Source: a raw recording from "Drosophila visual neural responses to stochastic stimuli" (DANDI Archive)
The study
The authors image neurons of the motion-detection circuit in the optic lobe of living fruit flies during visual stimulation. They alter ion channel expression in single cell types to ask how the timing of excitatory and inhibitory inputs relates to the speed tuning of motion detection.

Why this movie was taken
It belongs to the control recordings (female Drosophila melanogaster, no manipulation listed); other flies in the set carry RNAi against the calcium channel cacophony in CT1. Two-photon imaging (930 nm) of lobula terminals of the inhibitory amacrine cell CT1 with GCaMP6f, which brightens as calcium rises. One fluorescence panel, 195 frames, 0 to 59.69 s, about 0.31 s apart, each an average of 4 raw frames, so faster changes are blurred. Times assume 13 Hz; the series header says 3 Hz, taken to be an error. The clip is an excerpt from a longer recording. The stimulus during it and its timing are not stored. Stripes or uniform flicker are probably stray stimulus light. Frames appear already motion-corrected, which can leave black margins and jumps; one raw frame was moved back. Smoothed by 1 px, fixed contrast, bleaching uncorrected, scale not recorded, possibly rotated or mirrored.

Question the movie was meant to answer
Does calcium in CT1 lobula terminals of a control fly change during a visual-stimulus session, and if so where, when and how fast?

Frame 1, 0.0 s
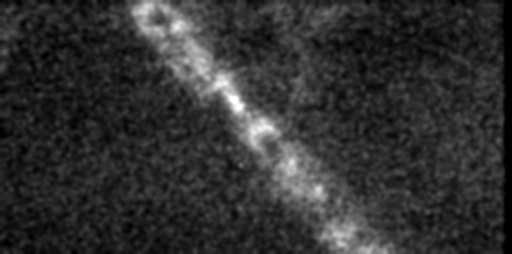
CT1 is a single wide-field GABAergic amacrine cell in each optic lobe, and its terminals in the first layer of the lobula form the band crossing this field. Known anatomy places one CT1 terminal in each visual column, beside the dendrites of T5, the OFF motion detectors. There, Tm cells such as Tm9 excite it, and it supplies inhibition to T5's trailing side. Thin connecting neurites leave the terminals electrically almost isolated, so in earlier work each one responded to its own patch of the visual world. Calcium entering a terminal, partly through cacophony channels, should drive GABA release; the wider study asks how the timing of that inhibition shapes T5's speed tuning. This fly still has its normal channels and provides the reference.

At this first moment GCaMP6f already reports signal along the whole layer, strongest in a compact knot midway and in a curved terminal beside it, while the surrounding neuropil is dim. Dark gaps within the band are probably unlabelled partner processes or tracts. One frame cannot separate higher resting calcium from more indicator or more membrane in focus, so the bright knot is not yet evidence of activity. Independent brightening of individual terminals would point to local, column-by-column signalling; simultaneous brightening would suggest a shared stimulus.

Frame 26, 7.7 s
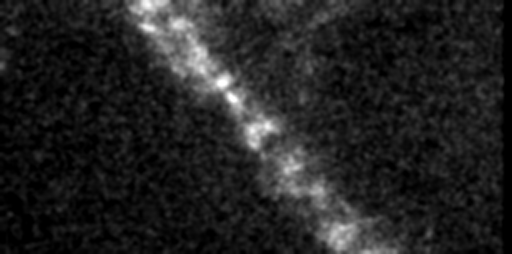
CT1's lobula terminals hold a fairly steady calcium level over these eight seconds: no terminal starts a clear, sustained rise, and the layer as a whole stays within a few per cent of its starting signal. The central knot now reads as two neighbouring spots. The one nearer the ring-shaped terminal at the end of the layer is strongest now, but it had faded at 1.2 s, recovered by 2.5 s and wavered since, so this is not yet a response. Such flicker could be small local calcium fluctuations in separate terminals, but photon noise or slight tissue movement through the focal plane explains it as well; the ring's changing outline favours some movement.

Faint stripes fill the field as one block from about 0.6 to 5.5 s and are then absent, probably stray stimulus light, so the fly may have been shown one display for five seconds and then another. The layer does not step up or down when they end; any calcium response here is either small or too brief to survive averaging. Steady GCaMP6f signal does not mean CT1 is silent, because a graded neuron can probably release GABA tonically at a constant calcium level.

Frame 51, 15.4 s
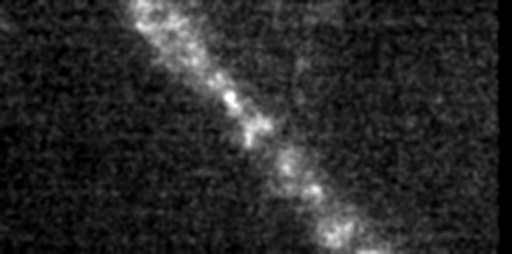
CT1's calcium probably falls in one part of the layer now, while the rest holds steady. The spot of the central pair nearer the ring, strongest at 7.7 s, drops by about 15% between roughly 11 and 12.3 s and stays low to 15.4 s. Its partner beside the curved terminal and the terminals further along do not follow. A single column losing signal while its neighbours keep theirs is what CT1's electrically isolated terminals would allow. In other flies CT1 terminals lower their calcium when light increases in their own patch of about 5 degrees (PMC8371135). A slight tilt of the tissue or a local change in what is in focus remains possible, because the two spots blur into a single streak around 14 s. The curved terminal beside them also keeps changing outline, but with no lasting loss of signal.

Stripes return from about 10.5 s and fill the field to the end of the interval, ten seconds after the previous block began. Stimulus light was probably reaching the detector, yet the terminals do not brighten together. The local fall begins within a second or so of their return, which may be coincidence: the same spot had also been weak early in the first block, but less so and not throughout. If the fly was seeing that light, any shared response of CT1 was weak or too fast to survive averaging.

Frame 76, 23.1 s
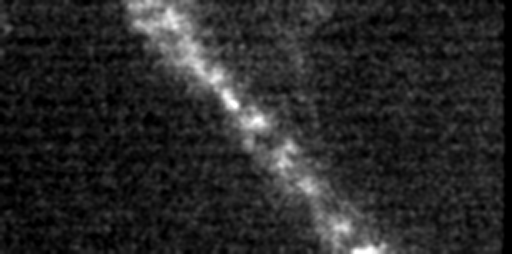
CT1's low spot in the central pair recovers in this interval, completing a local dip of nearly nine seconds. It stays about 15% down, joined from about 15.5 s by the part of the layer next to it on the ring side, and both return to their earlier level between 19.4 and 20.0 s. Over the same time the partner spot and the terminals further along change little and keep their outlines. The quick, shared recovery within one small stretch of the layer fits a calcium rise in one or two columns, though a local focus change is not excluded.

The change at 23.1 s looks more like the brain moving. The curved terminal loses most of one limb, the ring-shaped terminal collapses to a compact spot, and the terminal at the field's edge brightens. Several terminals changing outline at once, while the image margin also shifts, fits a slightly different slice through the layer.

Stripes end at about 16 s and return from about 21 s; between them the background light jumps from view to view and steps partway through the field at 20.6 s. Display light therefore probably alternates between five seconds of steady and five seconds of fluctuating light. The layer as a whole does not follow either change, and the local dip spans both kinds of light, so no simple link to the stimulus is shown.

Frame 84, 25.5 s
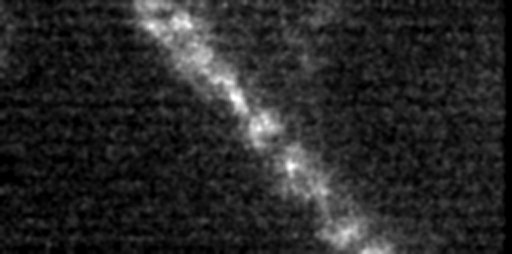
CT1's terminals mostly return to their earlier appearance, which supports brain movement rather than calcium as the cause of the 23.1 s change. The curved terminal regains its lost limb by 24.0 to 24.3 s, and the ring-shaped terminal shows its dark centre again at 24.3 and 25.2 s. The edge terminal does not keep its brightness: it is nearly lost at 24.0 and 24.3 s, returns at 24.6 s, fades at 25.2 s and is partly back at 25.5 s. GCaMP6f could follow swings this slow, but here they go with small shifts of the layer that carry that terminal across the image border, so its calcium cannot be read.

The central pair separates clearly at 24.6 and 25.2 s, then the spot nearer the ring softens into a streak, again within earlier flicker. No terminal well inside the field shows a sustained rise or fall, so calcium there probably remains near its baseline, leaving room for steady GABA release onto T5.

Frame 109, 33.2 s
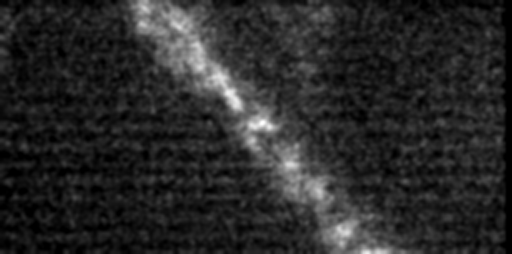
CT1's lobula terminals keep calcium close to baseline until about 30 s, then the layer dims slightly. The shared signal falls by about 4% from 30.7 s and is still low at 33.2 s. The fall is largest, near 10%, in the spot of the central pair beside the curved terminal and in the ring-shaped terminal, and small in the others. That spot stands out at 28.0 s and is weaker than its partner at 30.8 s. A modest calcium fall in some columns could look like this, and so could slow drift through focus; the uneven size does not decide between them.

The curved terminal splits into two limbs at 29.5 s, partly rejoins, and by 33.2 s is bright mainly in one limb. That resembles its change at 23.1 s, so slight movement through focus is the likelier cause of its shape.

Stripes stop at about 26 s, are absent for five seconds and return at 31.1 s. The weak dimming begins at about the same time as their return, but the earlier returns at 10.5 and about 21 s brought no comparable fall in the layer. If these stripes mark display light, CT1 shows no repeatable layer-wide response to it; brief or column-specific responses remain possible.

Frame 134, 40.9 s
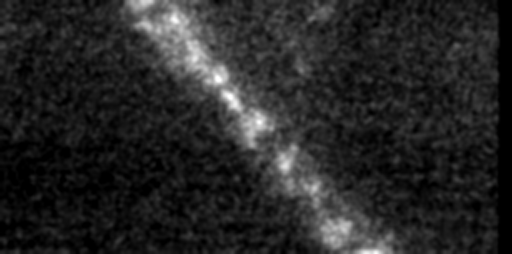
CT1's lobula terminals return from their slight dimming to about their usual level. The layer is about 3% low until roughly 35.7 s and close to its average from 36.2 s. After that it does not brighten as a whole, including at 38.5 and 39.7 s, when the middle of the layer looks stronger. The background light is raised at 38.5 s and over part of the field at 39.7 s, which accounts for most of that impression. Only the spot of the central pair nearer the ring remains above its own average, by 5 to 15% from about 36 s. This could be a small local rise in calcium, but it grows gradually and the spot's outline varies, so slow drift in focus fits too. At 40.9 s the curved terminal is more diffuse with almost unchanged signal.

Stripes stop at about 36 s, close to when the layer recovers. Earlier stripe transitions were accompanied by shifts of similar size in either direction, so this match does not establish a response. If the stripes mark display light, its change again leaves no repeatable calcium shift in CT1.

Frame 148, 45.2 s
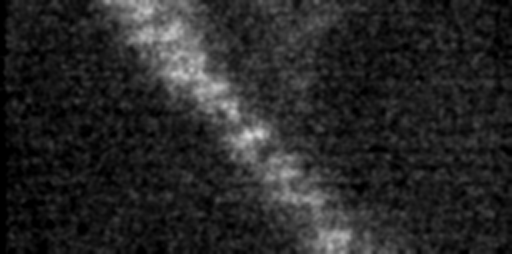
CT1's terminals keep roughly steady calcium until 44.9 s as a layer, and the dimming at 45.2 s is best explained by the brain moving. The shared signal falls by about 13% within 0.3 s. A fall in calcium could dim GCaMP6f, but it would leave the terminals sharp and in place. Instead the central streak and curved terminal smear out, the layer shifts, the black margin switches sides, and the terminal at the field's edge, very bright at 44.6 s, is lost. The fly probably moved or strained, shifting its brain during the averaged frames or through focus; a smaller calcium fall could be hidden beneath this.

Before that, the terminal just beyond the curved one loses about 20% of its signal between 41.5 and 43.7 s and stays low to 44.9 s, while the ring end of the layer grows somewhat brighter. Opposite changes in separate columns could be local calcium signals. The dimming terminal also turns more diffuse, so slow tilt or drift through focus before the jolt explains them as well.

Stripes run from about 41 s and weaken by 45.2 s; the terminals show no shared step when they appear. If the terminals regain their outlines and brightness, movement becomes the firmer explanation.

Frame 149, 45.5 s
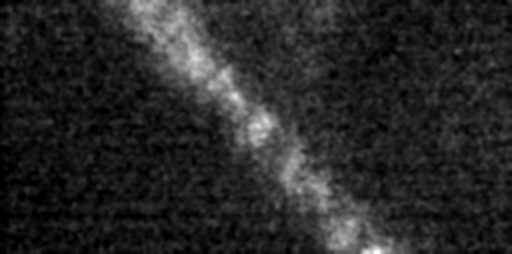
CT1's layer is moving back toward its earlier position, which makes brain movement the firmer explanation for the dimming at 45.2 s. Within about 0.3 s the layer shifts sideways and the black margin disappears. The bright terminal at the field's edge comes back into view, and the smeared terminal midway along the layer draws together into a compact, rounded spot. GCaMP6f could brighten this fast if calcium rose, but calcium would not move the terminals or change several outlines together.

Recovery is incomplete: the next terminal toward that edge is still a soft, elongated streak, and the rest of the layer remains diffuse. The brain has probably not fully returned to the same focal plane, or was still moving while these frames were averaged. The edge terminal's return therefore says little about its calcium, and a small calcium change elsewhere could still be hidden.

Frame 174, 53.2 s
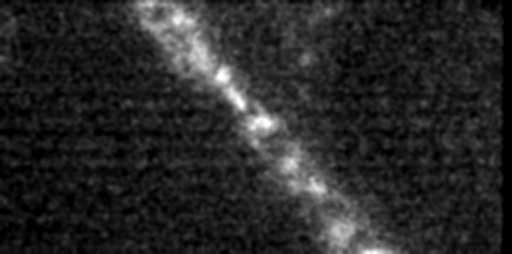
CT1's terminals are sharp again by 45.8 s, about 0.6 s after the jolt, confirming that brain movement caused most of the dimming at 45.2 s. The central pair regains its bright cores, the curved terminal its bright limb, and the next terminal toward the edge tightens from a streak into a spot. The layer's signal settles within about 4% of its level just before the jolt, which argues against a large lasting calcium change, though a brief one during the blur cannot be excluded.

From then on, calcium stays close to baseline along the layer. The curved terminal forms a clear arch at 48.0 and 52.0 s but is more compact at 53.2 s. Both spots of the central pair weaken by about 10% at 52.0 s and recover by 53.2 s, a size and duration that earlier flicker also reached. The next terminal toward the edge recovers from its low level before the jolt to slightly above average from about 49 s. The edge terminal dims and returns as the layer shifts against the image border.

Stripes end at about 46 s and return at about 51 s without a shared step in the terminals. If they mark display light, CT1 again shows no resolvable layer-wide response, though brief or column-specific signals could be missed.

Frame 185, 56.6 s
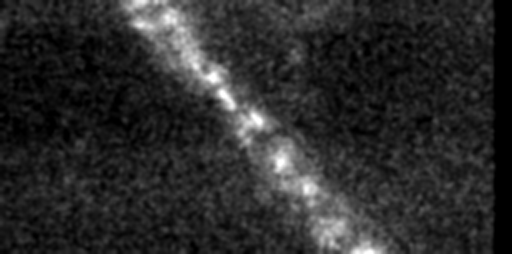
CT1's lobula layer brightens as a whole for the first time. From about 54.5 s the shared signal climbs over roughly two seconds, and by 56.0 to 56.6 s it stands about 7% above its level before 53.3 s. The rise appears in nearly every terminal, by several per cent in most and over 10% in the two terminals beyond the curved one. Their outlines stay as they were and the background light barely changes. A shared rise in calcium across columns could do this, as could a small change of focus or of laser power; the unchanged outlines make a large movement unlikely. If calcium did rise, GABA release onto T5 should have increased with it.

Against that rise the curved terminal dips at 55.4 s, turning dim and diffuse, and is restored by 55.7 to 56.0 s. GCaMP6f could report a local calcium dip this brief, but the layer shifts against the image border between 54.8 and 55.4 s and the outline softens, so a slight focus change is at least as likely. The edge terminal fades from 53.8 s and returns at 56.0 s as the border moves.

Stripes run until 56.0 s and then give way to smoother, uneven background. The rise begins before that switch, so the change of display light does not explain its onset.

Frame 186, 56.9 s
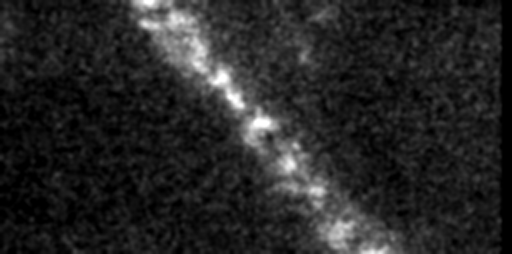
CT1's terminals keep the slightly raised signal they reached in the previous second, with no further shared rise or fall over this 0.3 s. The curved terminal regains its arch around a dark centre, its main limb looks slightly fuller and the central pair is a little stronger, while the core of the next terminal toward the edge softens and loses about 10%. Opposite changes in neighbouring columns are what isolated terminals seeing different parts of a stimulus could produce. However, one short step with changing outlines is no larger than earlier flicker, so photon noise or a slightly different focus explains it as well. 

The layer and the black margin move sideways together by about the same amount, so this jump is probably a change in frame alignment, not the brain moving. Sideways shifts in earlier notes are therefore weaker evidence of brain movement than the smearing and outline changes that came with them.

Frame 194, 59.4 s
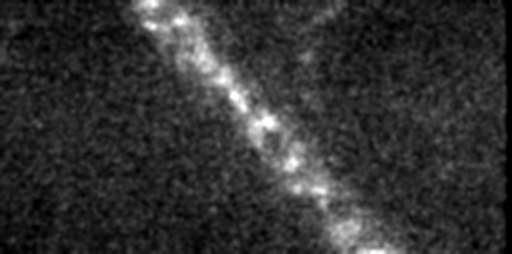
CT1's lobula layer stays about 7% above its level of the early fifties over these 2.5 s, and about 9% above the first seconds of the clip. The raised signal neither grows further nor falls back. The central streak stays bright throughout. Because the terminals keep their relative pattern, a modest shared rise in calcium is a fair reading, but slow change in focus, laser power or detection is not excluded. The curved terminal alternates between a compact spot and an arch around a dark centre, ending as a clear arch, with nearly constant total signal, which fits small focus changes and photon noise better than a calcium signal. The edge terminal is weakest at 57.2 s, when a margin opens on the opposite side of the image, and is strong again at 58.2 and 59.4 s, so frame alignment explains much of its flicker.

Background light is higher at 57.2 and 59.4 s than at 57.8 to 58.5 s, without a matching step in the terminals. The fluctuating light therefore drives no shared response slow enough to survive averaging. Across the minute CT1 shows no repeatable response to the display changes: the local dip from about 11 to 20 s and this late rise each occur once. Steady or slightly raised calcium could still support tonic GABA release onto T5.

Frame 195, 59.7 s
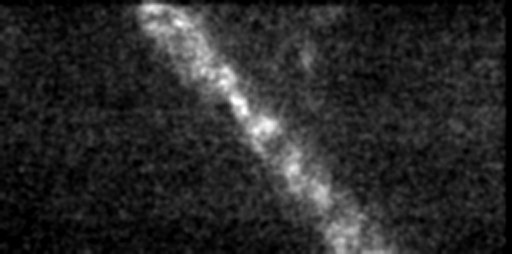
CT1's terminals show no clear calcium change in this last 0.3 s, and the layer ends still several per cent above its earlier level. The curved terminal loses much of its arch and becomes a softer patch, and the terminals beyond it, toward the field's edge, also soften, yet their total signal hardly falls, and the central streak stays bright. The clearest dimming is in the broad part of the layer between the central pair and the ring. GCaMP6f could register the start of a fall in calcium this quickly, but several outlines change at once and the curved terminal has alternated between these two shapes before. A slight focus change or photon noise is therefore likelier, and the clip ends before any recovery could be checked.

The edge terminal nearly disappears as the layer shifts toward that border and a margin opens on the opposite side, so its loss says nothing about its calcium. Background light also falls, without a matching step along the layer. The late shared rise has not reversed by the end, so its duration is unknown, and no repeatable response to the display is seen.

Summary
CT1 is one wide-field GABAergic neuron per optic lobe. In earlier work its columnar terminals acted almost independently, driven by Tm cells such as Tm9, and they inhibit T5, the OFF motion detector. CT1 terminals in the lobula raised calcium to dark bars and lowered it to bright bars in a patch about 5 degrees wide (PMC8371135). Calcium in each terminal should set its GABA release.

Here most terminals kept their GCaMP6f signal within a few per cent for much of the minute, with two larger excursions that kept their outlines. One spot of the central pair lost about 15% from roughly 11 to 20 s, joined by the adjacent stretch toward the ring from about 15.5 s, while the rest of the layer stayed steady; both recovered within about 0.6 s. From about 54.5 s nearly all terminals rose together, reaching about 7% above their earlier level by 56.6 s and staying there to the end. A layer dip of about 4% near 31 to 35.7 s is harder to separate from drift. At 23.1 s several terminals changed outline together, and at 45.2 s the layer smeared and lost about 13%; it was sharp again by 45.8 s, which fits brain movement.

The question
The movie answers it partly. Stripes, probably stray display light, filled the field for about five seconds in every ten, starting near 0.6, 10.5, 21, 31, 41 and 51 s. Between them the background light fluctuated from frame to frame, so the fly was probably shown steady and changing light in turn. The layer shows no repeatable difference between the two, and it does not follow the fluctuations; a shared response above about 2% would have been detected at this sampling. Faster, smaller or opposite responses in different columns remain possible. The changes that do occur are one local fall (over about a second, lasting nearly nine seconds) and one slow shared rise (about two seconds). Each occurs once, so neither can be assigned to the stimulus, and a contribution of focus, or for the rise laser power, is not excluded. Response speed cannot be measured from averaged frames; raw frames aligned to the stimulus record are needed.

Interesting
1. The local dip at 11 to 20 s is confined to one or two columns' width and ends abruptly. It could be one terminal seeing a brighter patch, or losing Tm drive, and would release T5 from inhibition there only. It outlasts both kinds of display light, so confidence is moderate that it is calcium and low on its cause. Imaging a calcium-independent red marker alongside would separate calcium from focus.

2. The late rise scales nearly the whole layer and keeps its pattern. Independent columns rising together suggest a shared input or a change of state; behavioural state alters the responses of motion neurons in other fly studies (PMC4443275). Laser power or focus could mimic it. Filming the fly's behaviour with a longer, ratiometric recording would test this.

3. The curved and ring-shaped terminals surround dark centres (0.0, 48.0, 59.4 s). CT1 terminals are tightly packed with those of Tm1, Tm2 and Tm9 (PMC6338461), so the gaps may hold Tm axons or T5 dendrites, placing inhibition close to its target. The shape recurs, but the partner is a guess. Two-colour labelling could test it.

